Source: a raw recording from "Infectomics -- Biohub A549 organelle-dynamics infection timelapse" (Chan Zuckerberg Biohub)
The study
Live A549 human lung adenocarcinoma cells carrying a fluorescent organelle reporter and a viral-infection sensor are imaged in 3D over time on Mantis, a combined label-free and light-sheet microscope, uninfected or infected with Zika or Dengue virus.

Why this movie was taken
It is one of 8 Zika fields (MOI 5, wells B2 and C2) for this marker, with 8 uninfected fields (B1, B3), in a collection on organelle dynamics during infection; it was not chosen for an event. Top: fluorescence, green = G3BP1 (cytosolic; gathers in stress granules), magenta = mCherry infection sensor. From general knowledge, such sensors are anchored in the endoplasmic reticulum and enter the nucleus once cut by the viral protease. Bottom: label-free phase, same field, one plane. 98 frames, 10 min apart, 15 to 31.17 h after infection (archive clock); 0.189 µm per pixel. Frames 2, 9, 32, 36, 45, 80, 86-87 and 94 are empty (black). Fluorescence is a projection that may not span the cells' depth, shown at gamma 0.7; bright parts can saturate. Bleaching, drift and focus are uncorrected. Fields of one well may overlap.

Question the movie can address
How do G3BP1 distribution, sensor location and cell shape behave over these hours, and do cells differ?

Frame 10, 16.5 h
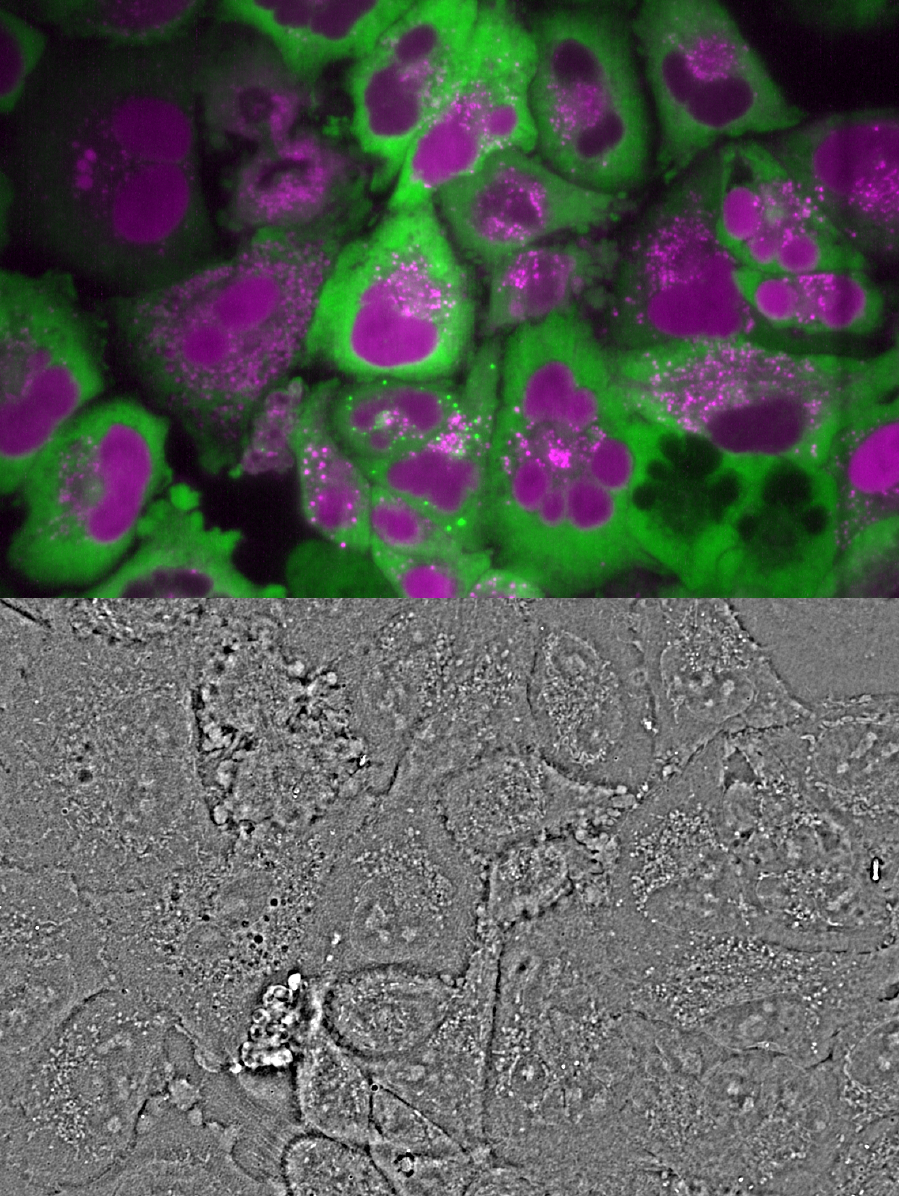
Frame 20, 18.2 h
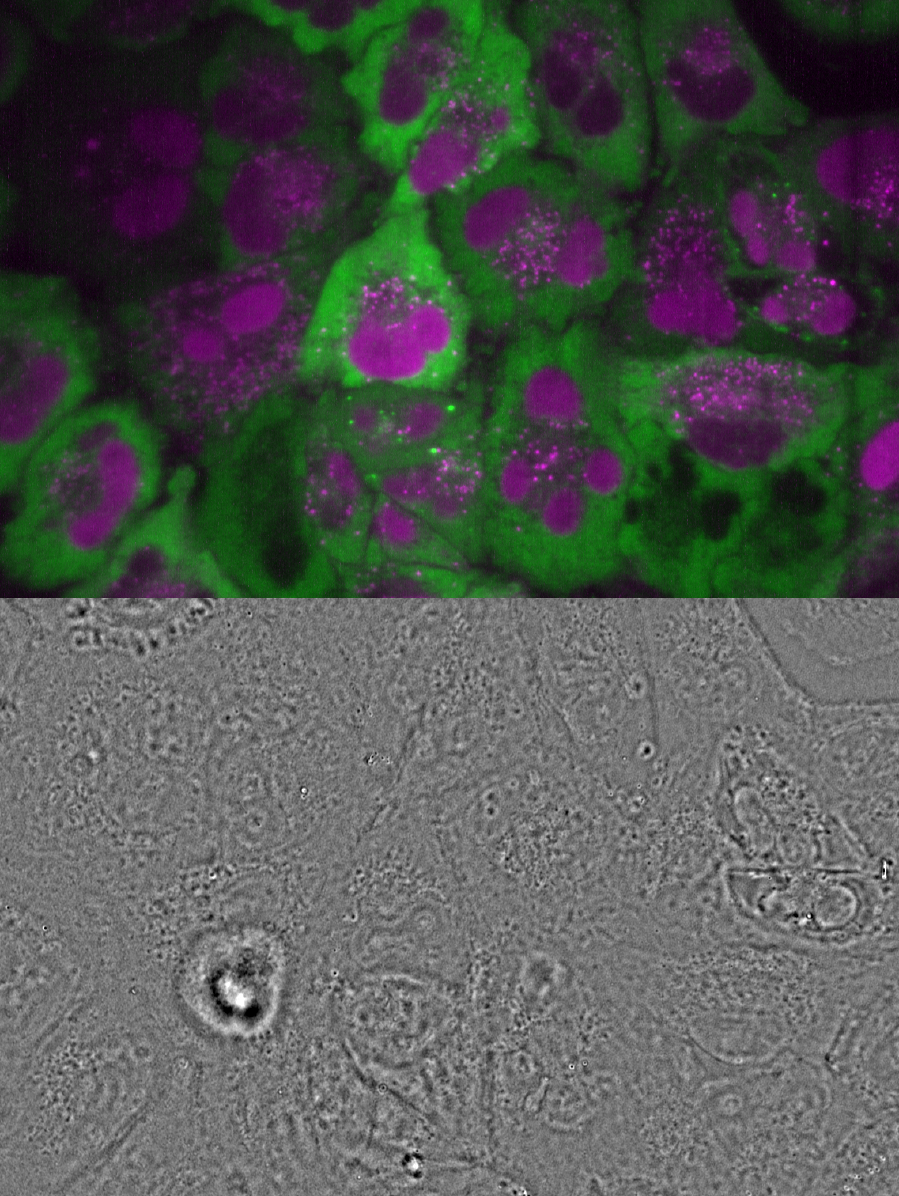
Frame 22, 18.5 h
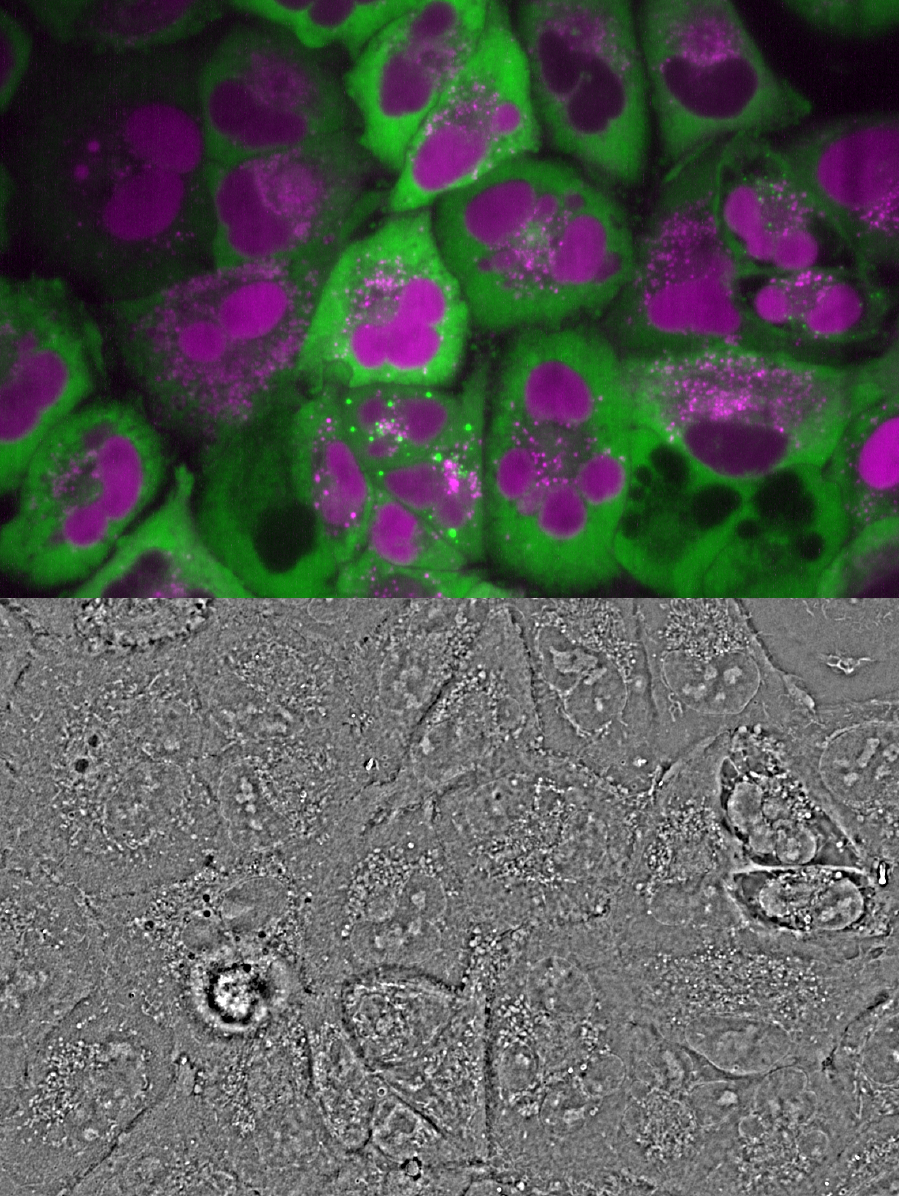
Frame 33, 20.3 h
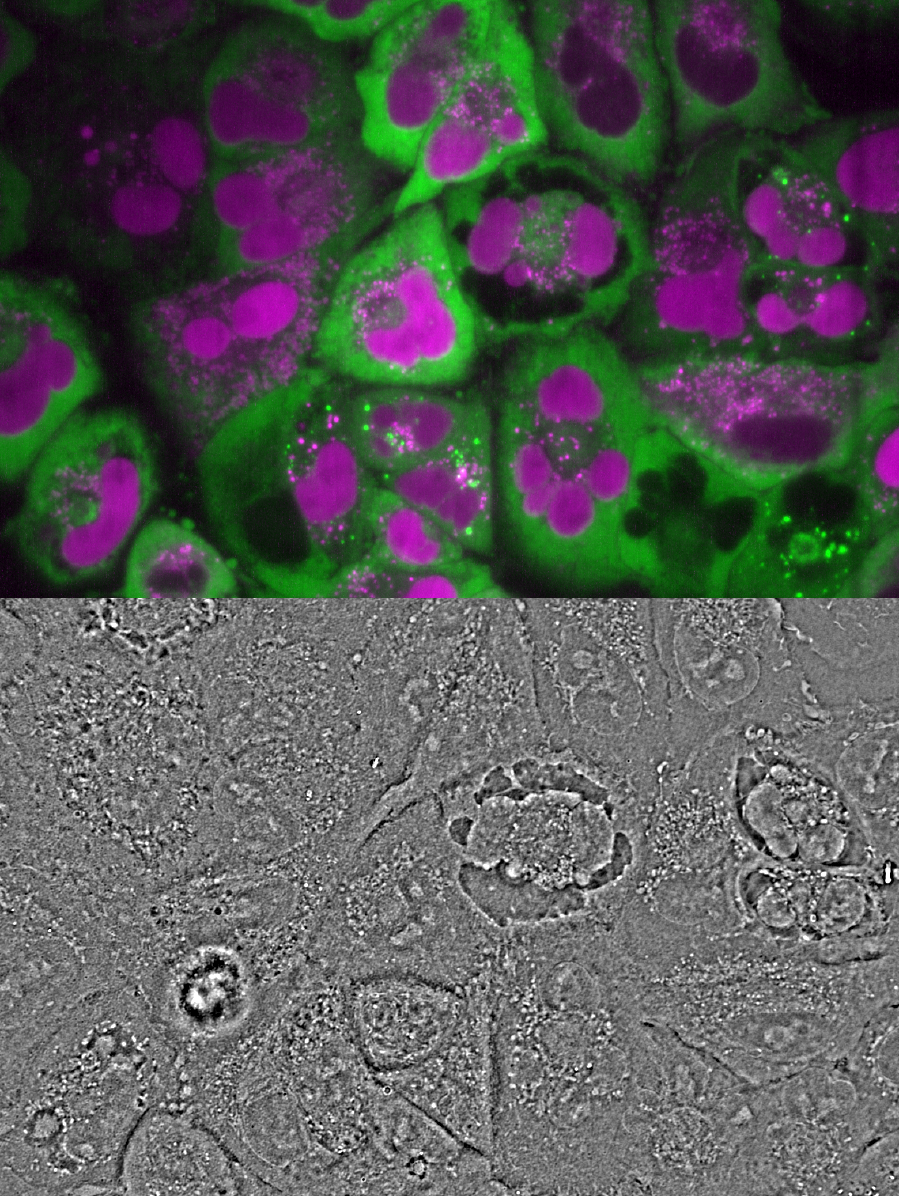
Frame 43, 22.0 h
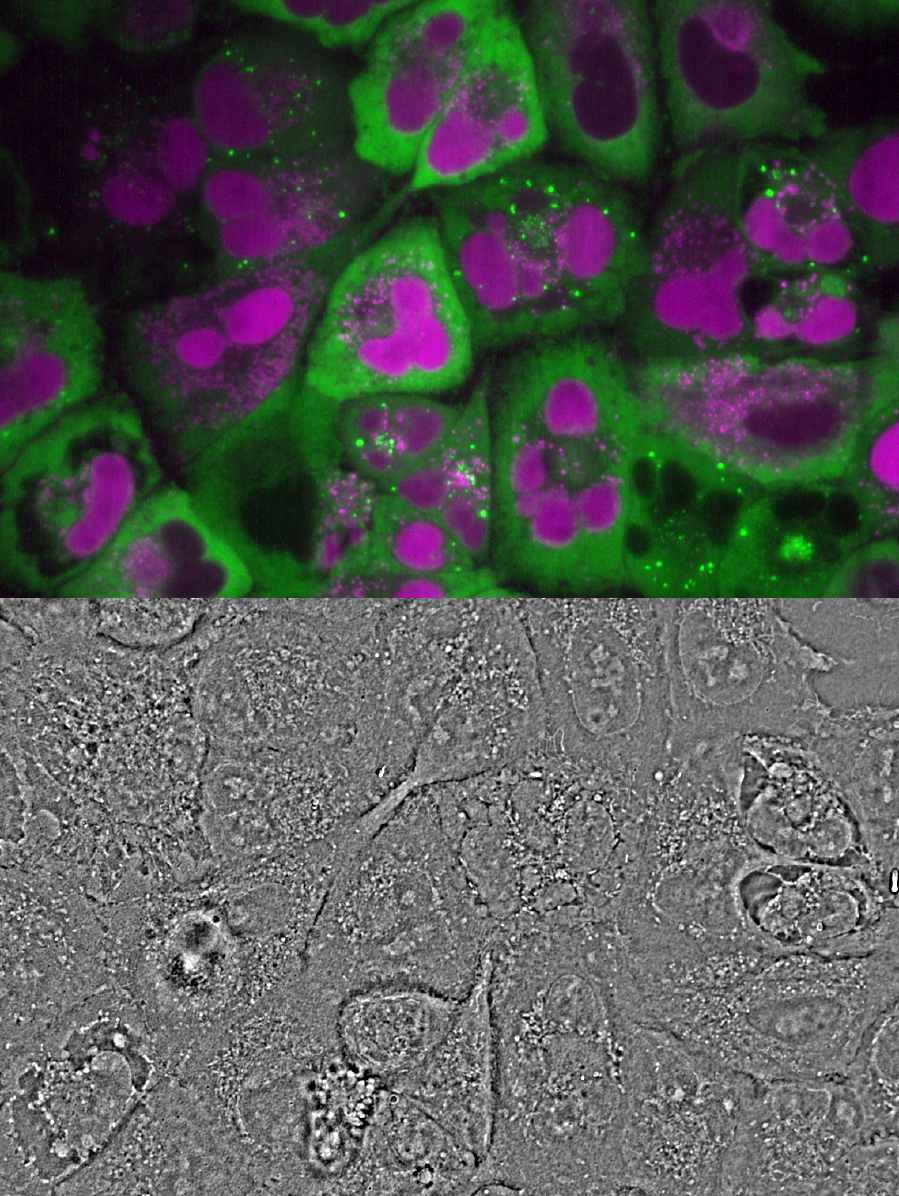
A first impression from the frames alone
The cells with most G3BP1 stay free of foci while dimmer cells condense it. Seen: the triangular cell and upper pair are the brightest G3BP1 cells and show no clear foci for 16 h, even when vacuolated. Much dimmer cells carry lasting foci, and the upper-left daughters were dim before their foci formed, so depletion does not explain them. Known: more G3BP1 generally lowers the threshold for granule assembly. Inference: the upstream stress signal, or a viral block on G3BP1, differs between cells and outweighs G3BP1 level. The relation is not strict, because the dim two-nucleus cell left of the triangular cell also lacks foci. A bright diffuse pool could hide small foci.

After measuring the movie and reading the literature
Bright G3BP1 cells can make foci after all
In one film of Zika-infected lung cells three bright G3BP1 cells stay smooth while dimmer neighbours make bright dots, but across four films 9 of the 16 brightest and 9 of the 16 dimmest tracked cells made dots, so the pattern does not hold as a rule.

What could not be tested comes first. The proposed causes, a differing stress signal or viral block, need stains or a challenge that these films lack. Cell labels were made by eye and unblinded. The count came out against the proposed rule.

The first reader saw something real in this field. Three of three named bright cells, the triangular cell and the upper pair, keep a smooth cytoplasm even as vacuoles open, while dimmer cells beside them carry lasting foci. Foci of typical size are not merely hidden: implanted in these cells, 95-100% were recovered, against under half of the faintest. Two upper-left daughters were dim before their foci formed, so depletion does not explain them.

The generalisation fails. Of 55 infected cells followed in four films from before foci, 9 of the 16 brightest and 9 of the 16 dimmest made foci. Foci-free cells started brighter in the main film (AUC 0.76, p=0.06) and, weakly, in two others; in the fourth, from the same well, the tendency reversed (AUC 0.24, p=0.09). Pooled, it is 0.56, p=0.44. That fourth film's brightest tracked cell shows many sharp foci from frame 74 while still bright. In well B2 a bright cell divides and both daughters make foci. A further film, viewed but not tracked, looks more like the first reader's pattern. A moderate relation is therefore not excluded.

Later, focus cells do look dimmer (pooled p=0.05). Around onset the diffuse signal falls in some cells, rises in the two dim daughters and stays level in others, and overall loss does not differ between groups (p=0.17). I do not claim that condensation causes dimness.

Could the image processing produce this? Foci are obvious in many cells and nearly absent in the one uninfected film viewed, so they are not a display effect. But a projection mixes concentration with cell height, may miss foci outside its depth, and could place foci of an overlapping cell onto a bright one. It could therefore weaken or distort a true relation with concentration.

My reading, at about 60%, is that starting reporter level is at most a weak predictor and that three neighbouring bright cells gave an impression of protection. An infection-driven switch is inference only. Three neighbouring cells start together across a blank frame, so cells may not act independently. The nearest paper opened, PMC10830107, already reports granules in about 10% of Zika-infected A549 cells; PMC7008361 describes small RNase L-dependent G3BP1 bodies in A549 cells, which these foci could be. What is left as new is a small live brightness test with no clear relation.

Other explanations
1. A real negative relation (high reporter protects, or marks cells not yet in translation shut-off). For: direction in 3 of 4 tracked movies plus untracked other2, late-frame difference. Against: other3 reversed, 9/16 brightest cells make foci, pooled p=0.44. About 20%.
2. Bright cells are only delayed, or censored by death or the end of the film. For: other3's brightest starts at about frame 74; daughter a4B at about 86-90, shortly before rounding. Against: other4 bright daughters at 50-52. No survival analysis was run. About 10%.
3. Brightness reflects cell height or optical section, not concentration. Cannot be excluded with these projections. About 7%.
4. Foci masked by the bright pool. Typical foci excluded by implants; faint ones, or foci outside the projected depth, are not. About 3%.
5. Depletion alone: rejected for the two upper-left daughters, possible in part for others.
6. A viral block on G3BP1 differing between cells: untested. A crude whole-disc sensor mean was lower in foci cells in all 3 C2 movies but not significantly (p=0.09, 0.47, 0.15) and does not resolve nuclear entry.

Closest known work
Nearest: PMC10830107 (opened, passages): about 10% of Zika-infected A549 cells contain stress granules at 24 h, nearly all p-eIF2a positive; wild-type A549 make RNase L bodies after dsRNA. Same: G3BP1 foci in some Zika-infected A549 cells. Differs: fixed cells; no per-cell G3BP1 level against later foci in the passages read. Left as new: only a live pre-onset brightness test, with a null pooled result.
PMC7008361 (opened, passages): small round G3BP1-positive RNase L bodies, independent of PKR and eIF2a phosphorylation, by dsRNA in A549/U-2 OS. Differs: no Zika or brightness test in passages read.
PMC6613768 (opened, passages): Huh7 + Zika, 1-25% of untreated infected cells have granules; arsenite granules reduced; G3BP1 abundance unchanged. Differs: fixed, other cell line.
PMC8857493, PMC11234502, PMC13426940: abstract openings only (flavivirus granule disassembly; antiviral condensates; sensor-specific granules). 
That more G3BP1 favours assembly is general knowledge here; Yang 2020 and Guillen-Boixet 2020 were seen only as reference titles in PMC8368218 (not opened).

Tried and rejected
Not possible here: raw-stack analysis, p-eIF2a, RNase L or capsid staining, arsenite challenge. Not done: blinded labels, survival analysis, tracking of other2. A low spot threshold (0.06) picked up texture in bright and uninfected cells, so 0.15 was used; its isolation rule undercounts clustered foci (even in the focus cell m7 implant recall was only 62-82%), so outcomes are labelled by eye. Two late cells (a10, a4B) were recoded as foci cells after; this moves the result against the first reader (other3 AUC 0.42 before, 0.24 after). b15 was dropped. Three sister pairs (m5a/b, a4A/B, c2a/b) share a precursor value, so 55 cells are 52 precursors. Discs include nuclei, vacuoles and sometimes neighbours; the c6 start value and late c3, c6, a6 tracks are doubtful. The first tracking run returned nothing. Saturation is under 0.1% of pixels in the main movie.

